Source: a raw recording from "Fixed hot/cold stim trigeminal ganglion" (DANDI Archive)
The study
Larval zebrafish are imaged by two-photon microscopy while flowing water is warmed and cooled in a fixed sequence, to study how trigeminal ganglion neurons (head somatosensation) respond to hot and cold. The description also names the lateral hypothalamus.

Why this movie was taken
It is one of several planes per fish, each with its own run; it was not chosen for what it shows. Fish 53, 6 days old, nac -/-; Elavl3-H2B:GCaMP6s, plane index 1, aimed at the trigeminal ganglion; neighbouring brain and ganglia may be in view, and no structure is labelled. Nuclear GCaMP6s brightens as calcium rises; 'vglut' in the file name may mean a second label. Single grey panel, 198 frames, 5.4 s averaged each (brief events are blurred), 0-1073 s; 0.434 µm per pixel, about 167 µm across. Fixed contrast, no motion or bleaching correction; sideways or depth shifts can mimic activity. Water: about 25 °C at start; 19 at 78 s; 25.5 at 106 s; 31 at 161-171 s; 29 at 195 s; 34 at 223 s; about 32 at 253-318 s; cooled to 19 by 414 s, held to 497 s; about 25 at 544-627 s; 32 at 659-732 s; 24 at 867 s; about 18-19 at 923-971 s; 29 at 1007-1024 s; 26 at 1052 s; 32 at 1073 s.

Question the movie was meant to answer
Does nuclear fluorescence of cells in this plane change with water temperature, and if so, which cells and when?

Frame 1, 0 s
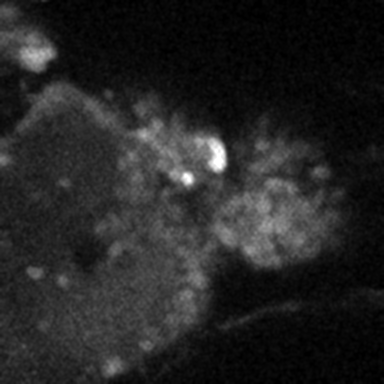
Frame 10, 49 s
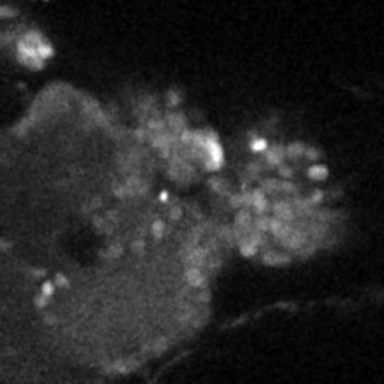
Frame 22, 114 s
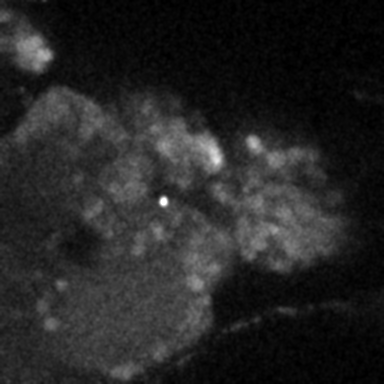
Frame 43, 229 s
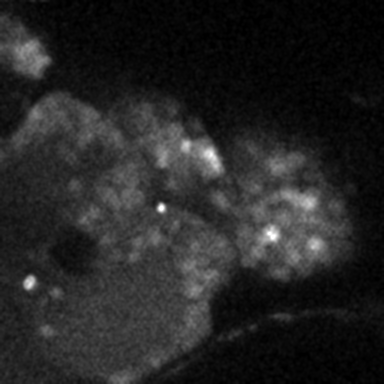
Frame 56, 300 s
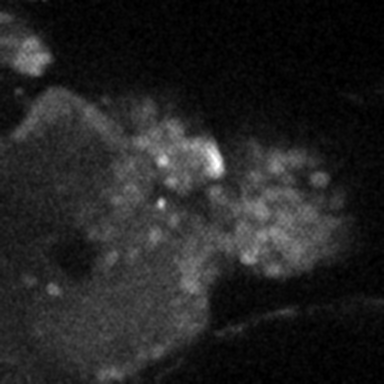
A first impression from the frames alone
Depth appears to follow the rate of temperature change and then relax, which is the same variable the phasic cold cells are said to encode. At steady 32 °C (300 s), 25 °C (610 s) and 19 °C (479-490 s) the section looks similar. During or just after fast warming (180, 550, 664-670, 1008-1040 s) the brain margin rounds and the gap opens. During or after fast cooling (87, 398-425, 784-822, 915-920 s) the gap spot dims and the crescent strengthens, and it recovers during holds. So sideways position follows temperature, as noted, but depth looks more like its derivative. Phasic rim fading and return of the gap spot therefore coincide in most cycles. The 49-60 and 120 s rim signals, seen with the gap spot still bright, escape this confound and are the strongest cold evidence. Thermal expansion that equilibrates across the mount or objective would explain it (inference).

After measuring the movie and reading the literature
Focus depth follows warming rate, then relaxes
In all four imaging planes of one fish, the slice in view shifts in depth after the water warms or cools quickly and mostly returns while temperature is held, so depth can mimic a brief temperature response, although about half of the cold-responding sites still brighten in at least one cold spell when depth is matched.

Not shown: what moves. There is no true z-stack, calcium-insensitive label or stage record, so the physical cause is inference. The pattern is counted in one fish.

In that fish the depth claim holds in 4 of 4 planes. Each plane was a separate run, so the others serve as a reference stack. A depth score from brain structure alone orders the planes and gives the same time course in all four runs (r = 0.83-0.97). It follows heating rate with a delay of 32-38 s (r about -0.9), and 0 of 169 shifted stimuli do as well. A model fitted on the first half predicts the second with r = 0.95. In plane 1, holds at 32, 25 and 19 °C have nearly equal depth. After fast warming the section matches the neighbouring held plane in 7 of 8 windows. Against a pure rate law: a delay is needed, a smaller temperature component remains (partial r up to 0.67), and the deeper-index planes have not fully returned by the end of the cold hold. Fish 45 is mixed and fish 48 is dominated by drift, so this is not a constant of the rig.

Sideways, one axis follows temperature at once and the other late. Unequal, opposing expansion of the set-up would fit; movement of the animal itself is not excluded.

The consequence for the cold cells is mixed. My first control, matched on brain depth, was wrong: scored in the ganglion, those frames lay at a different depth from the 365-428 s response. That largest event has no depth-matched warm control in this movie. With both brain and ganglion depth matched, and sites chosen from the large event but tested in other cold periods, 7 of 14 sites exceed every matched warm frame in at least one cold period: five at 49-85 s, two at 895-975 s (one shared), and one more in the cold hold. Matched frames are few (4, 5-7 and 4-5). The other 7, including the crescent (83% of variance explained by depth), cannot be separated from focus. The reader's 49-60 s evidence is thus upheld; the 120 s evidence is not, being at a warm-shifted depth near 25 °C. Whether cells adapt during holds is open: only 2 of 11 late frames match early depth, and cells there are still fairly bright.

Averaging over 5.4 s cannot create a 32-38 s lag shared by four runs; saturation is negligible.

The nearest paper opened, PMC7318612, corrects motor z-motion in mice, without temperature. What remains is a warning specific to these recordings: match depth in the ganglion, not only in the brain, before calling a cell phasic.

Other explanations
1. Depth follows absolute temperature: against, similar Z1 scores at 32, 25 and 19 °C and R2 0.07-0.48; but a smaller T component remains (partial r up to 0.67). As sole cause about 4%.
2. Score contaminated by neural activity: against, brain-only crop, clipped templates, 7 of 8 plane matches. The ganglion score is more exposed, since its template comes from a cooling period and the rim cells glow then. About 5%.
3. The animal moves or swells (vascular, muscular, osmotic): cannot be tested here. About 5%.
4. Phasic cold responses are only depth: excluded for 7 of 14 sites in at least one cold period, open for 7 of 14 and for the 365-428 s event; crescent R2 with depth 0.83.
5. Phasic decay during holds is only depth: open. Only 2 of 11 late frames in the 19 °C hold lie at the early brain depth, and there the cells are still fairly bright (site 0 3.26 of 4.68, site 2 4.37 of 4.56); in the third cold period 0 of 6 match.

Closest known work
PMC7318612 (opened): nearest. Estimates z in every two-photon frame by cross-correlation with a reference volume and corrects each ROI. Same: axial shifts of a few microns change fluorescence and mimic activity. Differs: running mice, vessel marker in a second channel; no passage contains 'temperature' or 'thermal'. PMC9946826 (opened by word search): cooling/warming two-photon imaging in mouse cortex, motion corrected with Suite2p; the passages returned mention no temperature-driven focus shift. PMC10022679 (not opened): axial and lateral drift registration. What is left: a measured, dataset-specific warning that depth follows lagged heating rate in one fish. Thermal focus drift itself is established knowledge.

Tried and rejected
Brain-only depth matching for cold cells (8 frames): withdrawn, see a check. Stricter match to the full 365-428 s ganglion depth with warm water: only 1 frame (801 s), during slow cooling, so no control. Whole-field embedding rejected for Z1. First registration script failed, rerun. Depth from the two sideways shifts: R2 only 0.42-0.49. Time constants are not well fixed (several short pairs, R2 0.87-0.89).
Could processing make it? The 5.4 s averaging is short against the 32-38 s lag, and depth moves at most 0.52 plane step per frame, so averaging blurs but cannot create the pattern. Saturated pixels are 0.03-0.04%; contrast is fixed within a movie. No projection is used. The clip covers 2574 of 2576 raw frames, so excerpting is not an issue.

